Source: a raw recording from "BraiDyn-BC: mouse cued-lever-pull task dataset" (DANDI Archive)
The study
The dataset pairs wide-field calcium imaging of the mouse dorsal cortex with behavioural measurements over 15 sessions in which 25 water-restricted, head-fixed mice learn to pull a lever after a tone for water. The same mice were also imaged at rest and, after training, under anaesthesia with sensory stimuli.

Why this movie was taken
It is one of the awake resting-state recordings, before the first training day. Male mouse VG1-GC#51 (VGluT1-Cre::Ai162, 108 days old) has GCaMP6s in excitatory neurons, imaged through the intact skull; the signal is population activity, not single cells. Olfactory bulbs are at top, visual cortex at bottom, left hemisphere on the left. Left panel: blue-excited fluorescence, fixed contrast. Right panel: blue minus violet (calcium-insensitive) dF/F, against each pixel's 25th percentile in the clip, -5.6% (black) to +27.5% (white); some blood-flow signal remains on vessels. The excerpt covers 0 to 59.4 s in 199 frames, each averaging 9 raw frames (about 0.3 s), so faster events are blurred. Motion-corrected by the authors; no bleaching correction; scale not recorded. No tones or rewards were given; no lever pulls or licks were detected. Load-sensor body movement was highest in the first 4 s, varied around the session average until about 32 s, then stayed mostly below it.

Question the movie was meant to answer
How is activity distributed across the dorsal cortex over time in an awake mouse without a task, and does it relate to body movement?

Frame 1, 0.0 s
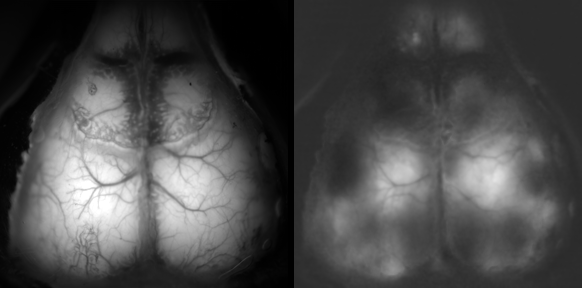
Excitatory neurons across the dorsal cortex and olfactory bulbs of this awake, head-fixed mouse carry GCaMP6s, which fluoresces more when spiking and synaptic input raise intracellular calcium. Each point pools many cell bodies and their neuropil, and the sensor's slow decay stretches brief bursts into signals lasting about a second. Frontal and motor areas lie behind the bulbs, somatosensory cortex further back and to the sides, retrosplenial cortex along the posterior midline and visual cortex at the back. Long-range axons, including callosal ones, link these areas, while thalamic input and neuromodulators shift their activity with movement and arousal. With no task, the recording asks which of these networks engage spontaneously and whether they follow the body.

The cortex starts in a regionally active state: calcium is high in paired patches on either side of the midline, probably the limb and trunk somatosensory areas and perhaps adjoining motor cortex, more extensively on the right. The bulbs and parts of the posterolateral cortex are moderately active, whereas most frontal cortex and a lateral patch in each hemisphere, possibly face or whisker cortex, are low. Body movement is near its peak in these first seconds, so sensory feedback from the limbs and trunk plus motor-related input could explain the pattern, though one frame cannot show that link.

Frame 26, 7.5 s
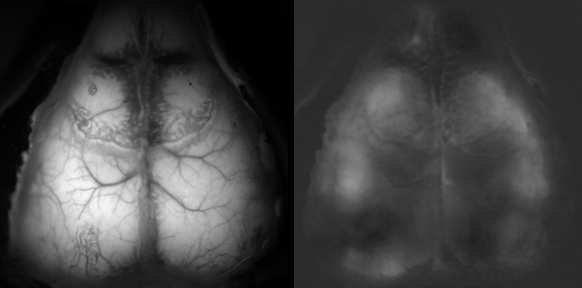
The cortex switches from one bilateral network to another within a few seconds. The putative limb and trunk areas stay strongly active through 3.9 s, and calcium in visual and posterolateral cortex peaks at about 3.0 s while frontal cortex is low. Limb and visual activity then declines together; the olfactory bulbs brighten until 4.5 s before they too fade, so they follow a separate drive. The limb areas have lost most of their signal by 5.7 s, when the lateral patch I took for face or whisker cortex dips below baseline on the right. By 6.3 s calcium has risen in frontal, probably motor, cortex and in left lateral somatosensory cortex, and at 7.5 s the lateral patch is active on both sides, more so on the left. A right posterolateral focus flares only briefly at 7.2 s.

Body movement was highest in the first 4 s, so the decline of limb-area activity from about 4 s fits falling sensory feedback and motor drive, with sensor decay smoothing the fall. The frontal and lateral rise needs new input, perhaps from whisking or facial movement that the load sensor would miss; no licks were detected. A spontaneous shift between networks is also possible. The near-symmetry suggests callosal coupling or shared thalamic or neuromodulatory drive.

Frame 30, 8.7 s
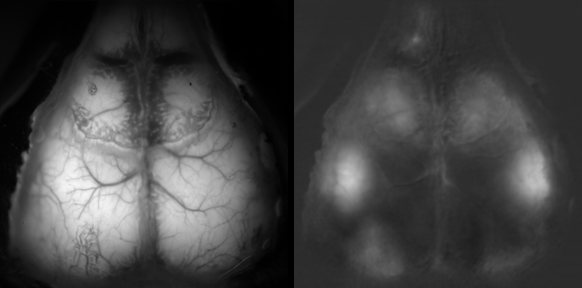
The cortex narrows its activity onto the lateral somatosensory patches, and the right one catches up with the left. The right patch dims slightly at 7.8 s, then climbs steeply from 8.1 to 8.7 s until it nearly matches the left, which also brightens. Excitatory neurons there are probably receiving a fresh burst of input, because sensor decay cannot produce a rise and blood flow usually changes more slowly and would not favour these matched patches.

Meanwhile the anterolateral frontal areas quieten and a weaker focus emerges closer to the midline in both hemispheres, near where whisker motor cortex would lie. Whisker motor and barrel cortex are strongly interconnected, so this pairing makes whisking or whisker contact more plausible, although whiskers were not measured here and spontaneous barrel activity also occurs in quiet mice. The late right-sided rise fits either callosal recruitment or a new thalamic volley to both sides. Left visual cortex activity spreads forward, while the limb areas stay quiet, so this is not a brain-wide arousal response.

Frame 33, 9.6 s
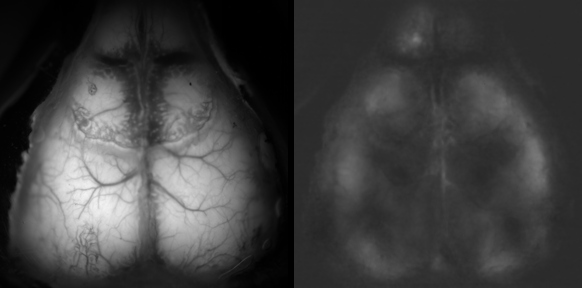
A brief, nearly cortex-wide burst of excitatory activity follows the focal lateral one. At 9.0 s calcium has jumped almost simultaneously in frontal, lateral somatosensory, retrosplenial and visual cortex of both hemispheres. The putative limb areas rise only slightly, and the olfactory bulbs barely join. This selectivity argues against a flash of illumination, and blood flow would usually change more slowly.

The 0.3 s averaging hides where the burst began. Shared thalamic or neuromodulatory drive, spread from the lateral patches through cortical connections, or a brief arousal or facial movement could each explain it. Its size and synchrony also recall the epileptiform events reported in some GCaMP6 mouse lines, but one event cannot establish that.

By 9.6 s most areas have dimmed sharply, and the lateral patches sit well below their 8.7 s level, so firing there has probably stopped abruptly, perhaps through inhibition. Weak activity persists in anterolateral frontal, lateral and posterior cortex, while the left bulb brightens modestly. The earlier whisker explanation covers the focal phase at best.

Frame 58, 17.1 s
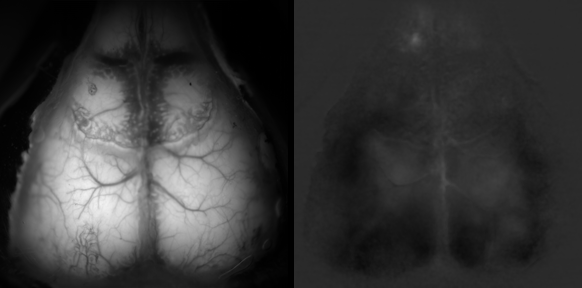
The cortex cycles through several bilateral networks, then produces a brief frontal burst before falling nearly quiet. At 10.8 s excitatory neurons in medial frontal and retrosplenial cortex are active together with the lateral patches and a posterolateral, probably visual, area, while the limb areas stay low. Retrosplenial and secondary motor cortex are connected (PMC12014379), so this midline pairing probably reflects such circuits. It fades by 11.7 s and returns at 12.3 s, after which the lateral patches and medial frontal cortex strengthen together to about 11% at 14.1 s.

Activity then passes to the limb areas, which the 9.0 s burst largely spared: they reach about 10% at 14.7 s as the lateral patches fade. Body movement averages 1.8 times the session mean from 14 to 16 s, its highest since the first 4 s, so limb feedback or motor drive again fits.

Most areas dim by 15.9 s. At 16.5 s frontal cortex on both sides jumps to about 11-17% within 0.3 s, limb areas rise less and visual and retrosplenial cortex hardly join; over half is lost by 16.8 s. This event is as brief and bilateral as the 9.0 s burst but more frontal, so the epileptiform possibility stays open. At 17.1 s lateral and visual cortex are below baseline, through reduced firing, residual blood-volume absorption, or both; faint limb-area signal and a focus in the left bulb persist.

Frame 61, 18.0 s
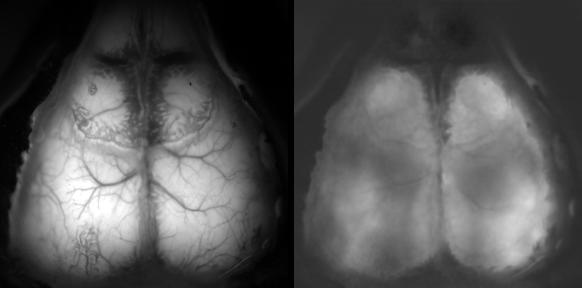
A nearly cortex-wide burst breaks a quiet of less than a second, and this one shows a lead. At 17.4 s frontal and lateral somatosensory cortex sink further below baseline while excitatory neurons in right posterolateral cortex, perhaps lateral visual or posterior barrel areas, begin to activate. By 17.7 s that focus has strengthened, and weaker activity appears in left posterolateral and right medial frontal cortex. At 18.0 s calcium is high across frontal, retrosplenial and posterior cortex in both hemispheres, strongest on the right. The limb areas rise less and the bulbs barely join.

The right-sided lead suggests recruitment through cortical and callosal connections, although uneven thalamic or neuromodulatory drive could look similar. The left lateral patch is still suppressed at 17.7 s and the right one overlaps the focus only slightly, so the patches probably did not start this burst. Like the 9.0 and 16.5 s events it is large and bilateral, so an epileptiform origin remains possible, but so does a repeated arousal or facial-movement response; body movement was only slightly above average.

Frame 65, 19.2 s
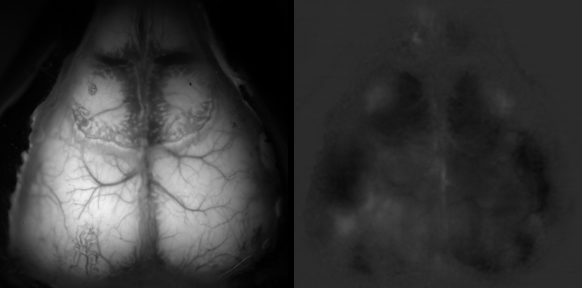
The burst peaks and then collapses, leaving much of the cortex below its resting level. At 18.3 s calcium is highest in right anterolateral frontal and posterolateral cortex, while the left hemisphere fills in and the putative limb areas join moderately. All dim by 18.6 s, and by 18.9 s most of the burst is gone. So steep a loss, given GCaMP6s's slow decay, suggests that excitatory firing stopped abruptly, probably through recruited inhibition or withdrawn input.

The lateral patches and medial frontal cortex sink below baseline together from 18.9 s and deepen by 19.2 s, while anterolateral frontal and left posterolateral cortex stay weakly active. Renewed suppression of spontaneous firing could explain this, since frontal and lateral cortex were already low before the burst; uncorrected blood-volume absorption may add to it.

Epileptiform events in GCaMP6 mice are usually briefer, and weaker or absent in visual cortex; none appeared in seven VGluT1-Cre mice with a different GCaMP6 reporter (PMC5604087). This burst's build-up over several frames and its strong posterior activity therefore weaken that reading slightly, although averaging, sensor kinetics and the different reporter line prevent a firm test.

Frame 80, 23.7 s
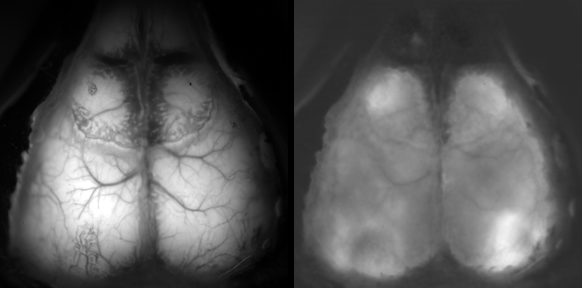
The cortex moves from isolated bursts to repeated swings between widespread activation and near-silence. Excitatory neurons are broadly active at 19.8, 22.2 and 23.7 s, but most areas fall below baseline at 21.6 s and are low again at 22.8 s, when anterolateral frontal cortex alone stays clearly active in both hemispheres. Several of these reversals take well under a second, so the troughs are probably neural silencing more than the blood-volume absorption I allowed for earlier.

The lead region changes: left posterolateral cortex is strongest at 19.8 s, anterolateral frontal cortex at 22.2 s and right posterolateral cortex, already rising at 23.4 s, at 23.7 s. The putative limb areas are relatively spared in the first two. They activate instead in a separate wave with frontal cortex at 20.4 to 20.7 s, while visual cortex is suppressed.

This resembles the alternating active and silent states known from quiet wakefulness, whose transitions local inhibition helps to control (PMC5444901). The resemblance is incomplete: body movement is 1.2 to 1.4 times the session average here, so low arousal is only a guess, and arousal was not measured. The shifting focus argues against one fixed epileptic focus. Movement is only slightly raised and does not readily explain each swing.

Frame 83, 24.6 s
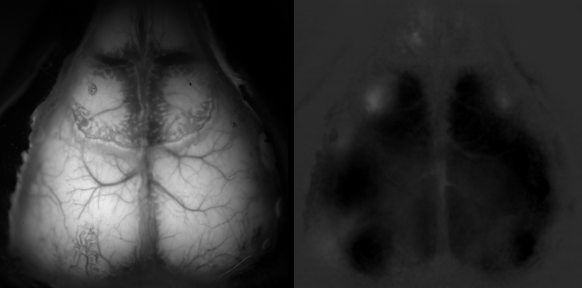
The 23.7 s burst collapses into a widespread trough, about as deep as the one at 21.6 s, as excitatory neurons across most of both hemispheres fall quiet together. About half of the calcium signal is gone by 24.0 s, including at the right posterolateral focus, and nearly all by 24.3 s. By 24.6 s medial frontal cortex, the lateral patches and a spot in each visual area are near or beyond the display floor, while the limb areas and retrosplenial cortex sink less.

The left visual spot was already weak inside an active surround during the burst, so that surround may be higher visual areas while primary visual cortex stayed less active. Anterolateral frontal cortex again outlasts the rest, more on the left, perhaps through continued local firing or slower decay from its stronger activation. The left bulb focus persists independently.

Large vessels now look brighter than the tissue around them, reversing their contrast during the burst. The drop therefore lies mainly in GCaMP-bearing tissue, which supports neural silencing, probably through inhibition or loss of corticothalamic drive, although residual blood-volume absorption may deepen it.

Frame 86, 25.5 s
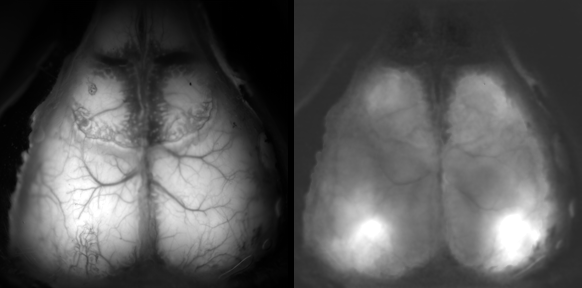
Another widespread burst ends the deep trough, and excitatory neurons in posterolateral cortex again lead it. At 24.9 s the silence deepens in the lateral patches and retrosplenial cortex, making this the lowest cortical state so far, while the last anterolateral frontal activity fades. By 25.2 s two posterolateral foci, the right stronger, rise while most other cortex is still below baseline. Within the next 0.3 s activity covers both hemispheres, peaking in these foci at the display ceiling; the limb areas join moderately, but the bulbs do not.

The foci arise at the anterior edge of the suppressed visual spots and then extend over them, so what I called primary visual cortex is not persistently excluded. A right-sided posterolateral lead also opened the 18.0 and 23.7 s bursts, so this region may be a favoured starting point. Silence may let synapses and excitability recover, making a strong rebound through corticocortical and callosal connections possible, but shared thalamic drive could produce the same near-symmetry. Body movement stays near average, so it does not readily explain the burst.

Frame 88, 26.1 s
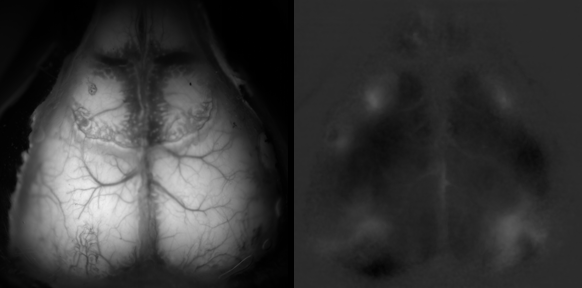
The burst collapses as quickly as it rose, and excitatory neurons across most of both hemispheres return to a trough within about 0.6 s. By 25.8 s calcium has fallen everywhere; the putative limb and lateral areas lose about 55 to 60% of their signal on both sides, so the two hemispheres shut down together. By 26.1 s most cortex is below baseline, with lateral somatosensory cortex and a far-posterior left visual spot among the lowest.

The posterolateral foci and anterolateral frontal cortex outlast the rest, probably because they were activated most strongly or keep firing locally. The left visual spot joined the burst yet is now suppressed beside a still-active focus, so this shutdown is regional, perhaps through local inhibition.

Raw fluorescence falls too, so violet subtraction did not create the drop. Still, it is steep for GCaMP6s: silencing probably dominates, but residual blood-volume absorption may again contribute, so I cannot time firing from it. The repeating burst-trough cycle still fits slow cortical fluctuations, with body movement offering no clear trigger.

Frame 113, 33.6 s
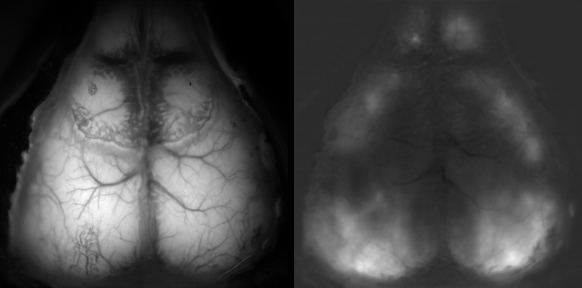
The cortex goes through two more widespread bursts and three deep troughs, then settles into a visual, anterolateral and olfactory pattern. Excitatory neurons across most of both hemispheres are quiet at 26.4 to 26.7 s, active at 27.0 s, notably in frontal and retrosplenial cortex, quiet again at 27.9 s and active at 28.2 s, strongest in posterolateral and visual cortex. At 30.0 s much of visual cortex reaches the display floor on both sides, more extensively than at 24.6 s. Silencing probably contributes, but blood volume rising after the visual activation could exaggerate it.

Frontal, limb and lateral cortex return together at 30.3 s while visual cortex is still suppressed. Visual cortex then recovers one hemisphere at a time: the right exceeds 10% by 31.2 s, the left only by 32.7 s. So long an interhemispheric delay is hard to explain by callosal spread alone and suggests separate thalamic or visual input. By 33.6 s visual cortex is strongly active on both sides and the right bulb has brightened, while limb and midline areas are quiet.

Body movement falls below average after about 32 s, so low limb feedback fits. Sniffing or facial movement could engage the bulbs and anterolateral cortex, and eye opening or visual input the visual areas, but none was measured. The maps change little from 32.7 to 33.6 s, which suggests a steadier state.

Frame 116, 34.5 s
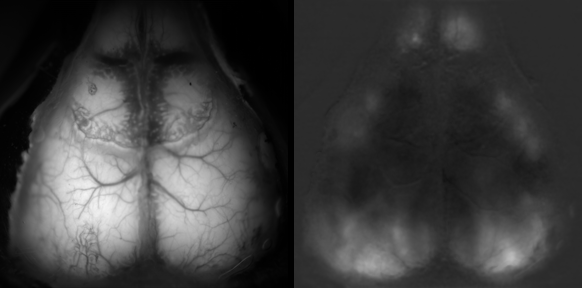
The cortex holds its visual, anterolateral and olfactory pattern while most of it quietens gradually, supporting the steadier state suggested at 33.6 s. Excitatory activity in the anterior part of the visual and posterolateral region fades first, leaving the far-posterior visual foci and a medial visual strip on the left as the strongest cortical signals. Anterolateral activity changes little until 34.2 s, then weakens clearly on both sides by 34.5 s, as medial frontal, limb and lateral somatosensory cortex sink further below baseline.

Unlike the earlier collapses, the visual decline is slow enough for GCaMP6s decay after reduced input, so abrupt inhibition is not needed there. The below-baseline areas need reduced spontaneous firing, residual blood-volume absorption, or both. The bulbs stay active, especially the right, probably because olfactory drive, perhaps linked to breathing, continues independently of cortex. Low body movement fits the quiet limb areas but does not explain the sustained visual activity.

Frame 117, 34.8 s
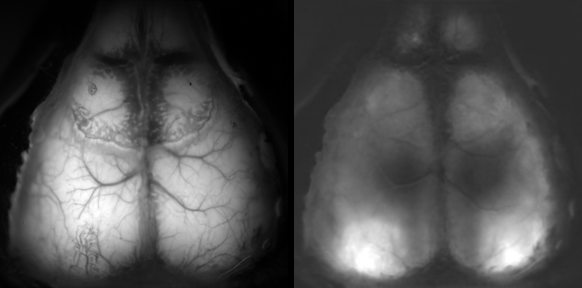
The cortex breaks out of its quiet visual pattern into another widespread burst, so the steadier state I suggested at 33.6 s was only a pause between bursts. Within one 0.3 s step, excitatory neurons activate across frontal, lateral somatosensory and retrosplenial cortex of both hemispheres, areas that were mostly below baseline at 34.5 s. The far-posterior visual foci, still active beforehand, climb to the display ceiling. The putative limb areas only recover to about baseline, repeating the sparing seen at 9.0 s.

The right bulb dims as the cortex brightens, which argues against a change in illumination and suggests that olfactory drive does not trigger the burst. Ongoing visual activity may have seeded it through corticocortical and callosal connections, but shared thalamic or neuromodulatory input could recruit both hemispheres this fast, and averaging hides any lead. Body movement is now mostly below average, so gross movement is an unlikely cause; facial movement or a brief arousal remains possible.

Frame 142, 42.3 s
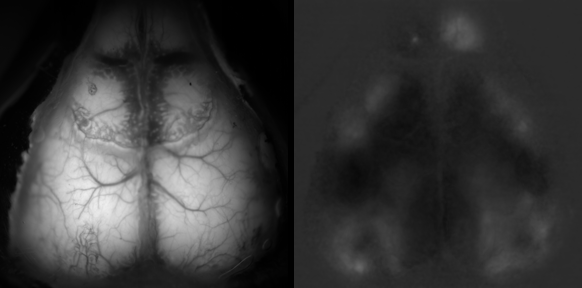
The cortex completes one burst-trough cycle, enters the anterolateral, visual and olfactory pattern of 33.6 s again, and bursts out of it a second time. By 36.0 s lateral somatosensory, anterolateral frontal and much of visual cortex are deeply quiet, while limb and retrosplenial areas stay nearer baseline. Excitatory neurons in lateral somatosensory, medial frontal and right visual cortex become modestly active by 37.2 s, and the lateral and medial frontal pair strengthens by 38.1 s, much as it did before the 9.0 s burst. At 38.4 s nearly the whole cortex is active, limb and retrosplenial areas included, most strongly in left lateral cortex.

This limb recruitment occurs while body movement is at its lowest of the minute so far, so internal corticothalamic or callosal drive is a better guess than limb feedback. It also weakens my use of low movement to explain quiet limb areas.

From 40.2 to 41.1 s activity has retreated to anterolateral and visual cortex, with retrosplenial cortex suppressed. Visual cortex then climbs at 41.4 s and a cortex-wide burst follows at 41.7 s, peaking in left visual cortex at about 24%; most of it is gone by 42.3 s. As at 34.8 s, visual activity precedes the burst and may seed it. The right bulb, near baseline at 38.4 s, brightens meanwhile, perhaps with sniffing or a changed arousal state.

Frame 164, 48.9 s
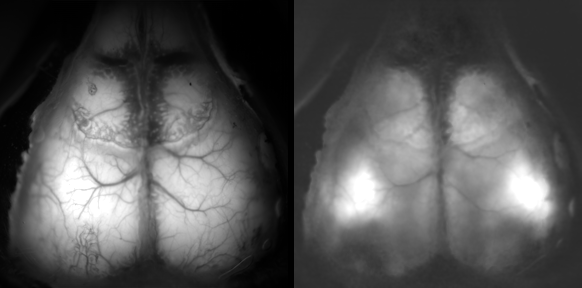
The cortex produces two bursts in quick succession, then concentrates its activity in the matched lateral somatosensory patches. At 43.2 s excitatory neurons in frontal cortex, limb areas and left lateral cortex activate, more on the left, while visual cortex hardly joins. Most of this is lost by 43.8 s. At 44.4 s a second, more symmetrical burst covers both hemispheres, including visual and retrosplenial cortex, and it collapses by 45.3 s into one of the deeper troughs of the minute so far. By 45.6 s the posterolateral foci have recovered first.

Medial frontal cortex rises from 45.9 s, and by 46.5 s it, retrosplenial cortex and the patches are all modestly active. The patches then strengthen to about 16% by 47.7 s and reach the display ceiling by 48.9 s. Medial frontal foci strengthen with them and the limb areas rise to about 15%, but left visual cortex stays low. This repeats the 8.7 s pairing, so a barrel and whisker-motor circuit becomes more plausible. Whisking or whisker contact could drive it even with little body movement, as could spontaneous corticothalamic recruitment. The right bulb has returned to baseline, so this network does not depend on strong olfactory activity.

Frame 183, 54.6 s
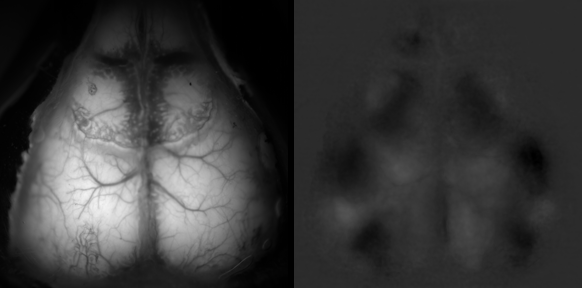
The cortex sustains its lateral and medial frontal network for about 3 s, then passes through another widespread burst into a trough. From 48.9 to 51.6 s, excitatory neurons in both lateral somatosensory patches and the medial frontal foci stay active together, while the limb areas dim by 49.8 s and visual activity shifts between hemispheres. GCaMP6s decay alone would not hold the signal this long, so input probably continues. Sustained co-activity strengthens the barrel and whisker-motor reading, though whisking remains unmeasured.

By 52.8 s medial frontal and right lateral activity has weakened while the posterior part of the left patch stays strong; by 53.4 s that left posterior part is the main remnant. At 53.7 s both hemispheres are active, including limb and retrosplenial areas, with left posterior cortex strongest, so the burst may have grown from this remnant. By 54.6 s the patches, frontal cortex and both visual spots are below baseline, whereas the limb areas stay slightly above. Blood volume raised by the preceding activity could deepen the trough in the patches, but silencing probably contributes. Low body movement again offers no clear trigger.

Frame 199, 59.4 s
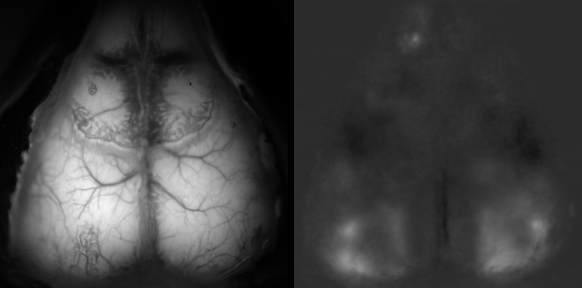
The cortex goes through two more widespread bursts, with visual and olfactory activity between them. Excitatory neurons in anterolateral frontal cortex rise first, at 54.9 s, and peak at about 24% on both sides at 55.2 s. As they fade, posterolateral and then visual cortex strengthens, so that by 56.7 to 57.0 s visual cortex dominates, more on the right, while frontal and lateral areas fall below baseline. Both bulbs brighten, and the left stays active to 58.2 s, perhaps with sniffing.

The left lateral patch reactivates weakly at 58.5 s, and at 58.8 s calcium jumps across frontal, lateral and posterior cortex of both hemispheres, strongest in right visual cortex. The limb areas rise only to about 7% and the bulbs do not join. Within 0.6 s most of it is gone, leaving visual cortex as the main remnant at 59.4 s, surrounding a dimmer centre on the left; higher visual areas may outlast a quieter primary visual cortex. Anterolateral cortex is now quiet although visual and left bulb signals persist, so the earlier visual, anterolateral and olfactory grouping is not a fixed unit.

Across the minute, activity cycles among bilateral networks with only a loose relation to measured body movement; arousal and facial movement remain plausible, unmeasured drivers.

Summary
Excitatory neurons across the dorsal cortex are linked by corticocortical, callosal and thalamic connections known from other work. GCaMP6s reports their pooled calcium, smoothed by its slow decay. Over this minute, activity moved among largely bilateral networks:
- From 0 to about 4 s, the putative limb and trunk areas were strongly active. Activity then moved to frontal and lateral somatosensory cortex by 7.5 s.
- The lateral patches, which lie where whisker-pad stimulation excites another mouse of this line, were active with medial frontal foci at 8.7, 14.1 and 38.1 s and from about 47 to 52 s.
- About 16 widespread bursts interrupted these patterns, for example at 9.0, 18.3, 25.5, 34.8, 38.4, 41.7, 44.4, 53.7 and 58.8 s. Most lasted only 0.4 to 0.8 s and many collapsed into troughs, most closely spaced from 18 to 29 s.
- Visual cortex dominated at 33.6 s and, with the bulbs, at 57.0 s.

The fast collapses suggest that firing stopped, through inhibition or lost thalamic drive, with blood volume perhaps deepening the troughs. The bulbs mostly followed their own course.

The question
The movie answers the first part clearly: activity is neither uniform nor fixed, but alternates among regional bilateral patterns, widespread bursts and near-quiet. The frames at 0.0, 17.1, 25.5, 34.8 and 59.4 s show this range.

It answers the movement part only weakly. Limb-area activity was strong while body movement was highest, in the first 4 s, and rose again at 14.7 s during the next most active period, which fits sensory feedback and motor drive. Over 2 s steps limb-area signal correlates with movement (about 0.65), but almost all of that comes from the first 4 s; without them it is 0.0 to 0.15. Widespread bursts continued when movement was near or below average (25.5, 34.8 s), and the limb areas joined at 38.4 and 48.9 to 53.7 s without raised movement. Gross movement therefore does not readily explain most of the activity; whisking, facial movement, breathing and arousal were not measured.

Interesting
1. Bursts had different starting regions. Posterolateral or visual cortex led those at 18.0, 23.7 and 25.5 s; visual activity preceded those at 34.8 and 41.7 s, lateral and medial frontal cortex those at 9.0 and 38.4 s, and anterolateral frontal cortex those at 22.2 and 55.2 s. Any active network may be able to ignite the rest, or thalamic input may arrive unevenly. Confidence in the varied leads is moderate, because 0.3 s averaging hides some. Faster imaging, then local silencing, would test this.

2. The bursts are unusually frequent and brief here: about one every 4 s, whereas one-minute excerpts of two other untrained mice at rest and two task sessions of this mouse show few or none as brief and widespread. Their size, bilateral symmetry and rate match epileptiform events in some GCaMP6 mice, but those are usually weaker in visual cortex and were not found in seven VGluT1-Cre mice with another reporter (PMC5604087). A spontaneous resting state remains possible. Simultaneous electrical recording would decide it.

3. The limb areas rose little in several widespread bursts (9.0, 34.8 s) but joined others (38.4, 53.7 s). Their thalamic input or local inhibition may gate recruitment. I am confident of the variation, less so of the area's identity or the cause. Limb stimulation would map the area; thalamic recordings would test the gate.

4. Visual activity surrounded a dimmer centre on the left in the wake of several bursts (24.3, 28.8, 59.4 s), perhaps higher visual areas outlasting a quieter primary visual cortex. Confidence is low, since blood volume could also dim the centre. Retinotopic mapping, pupil tracking and better haemodynamic correction would test it.

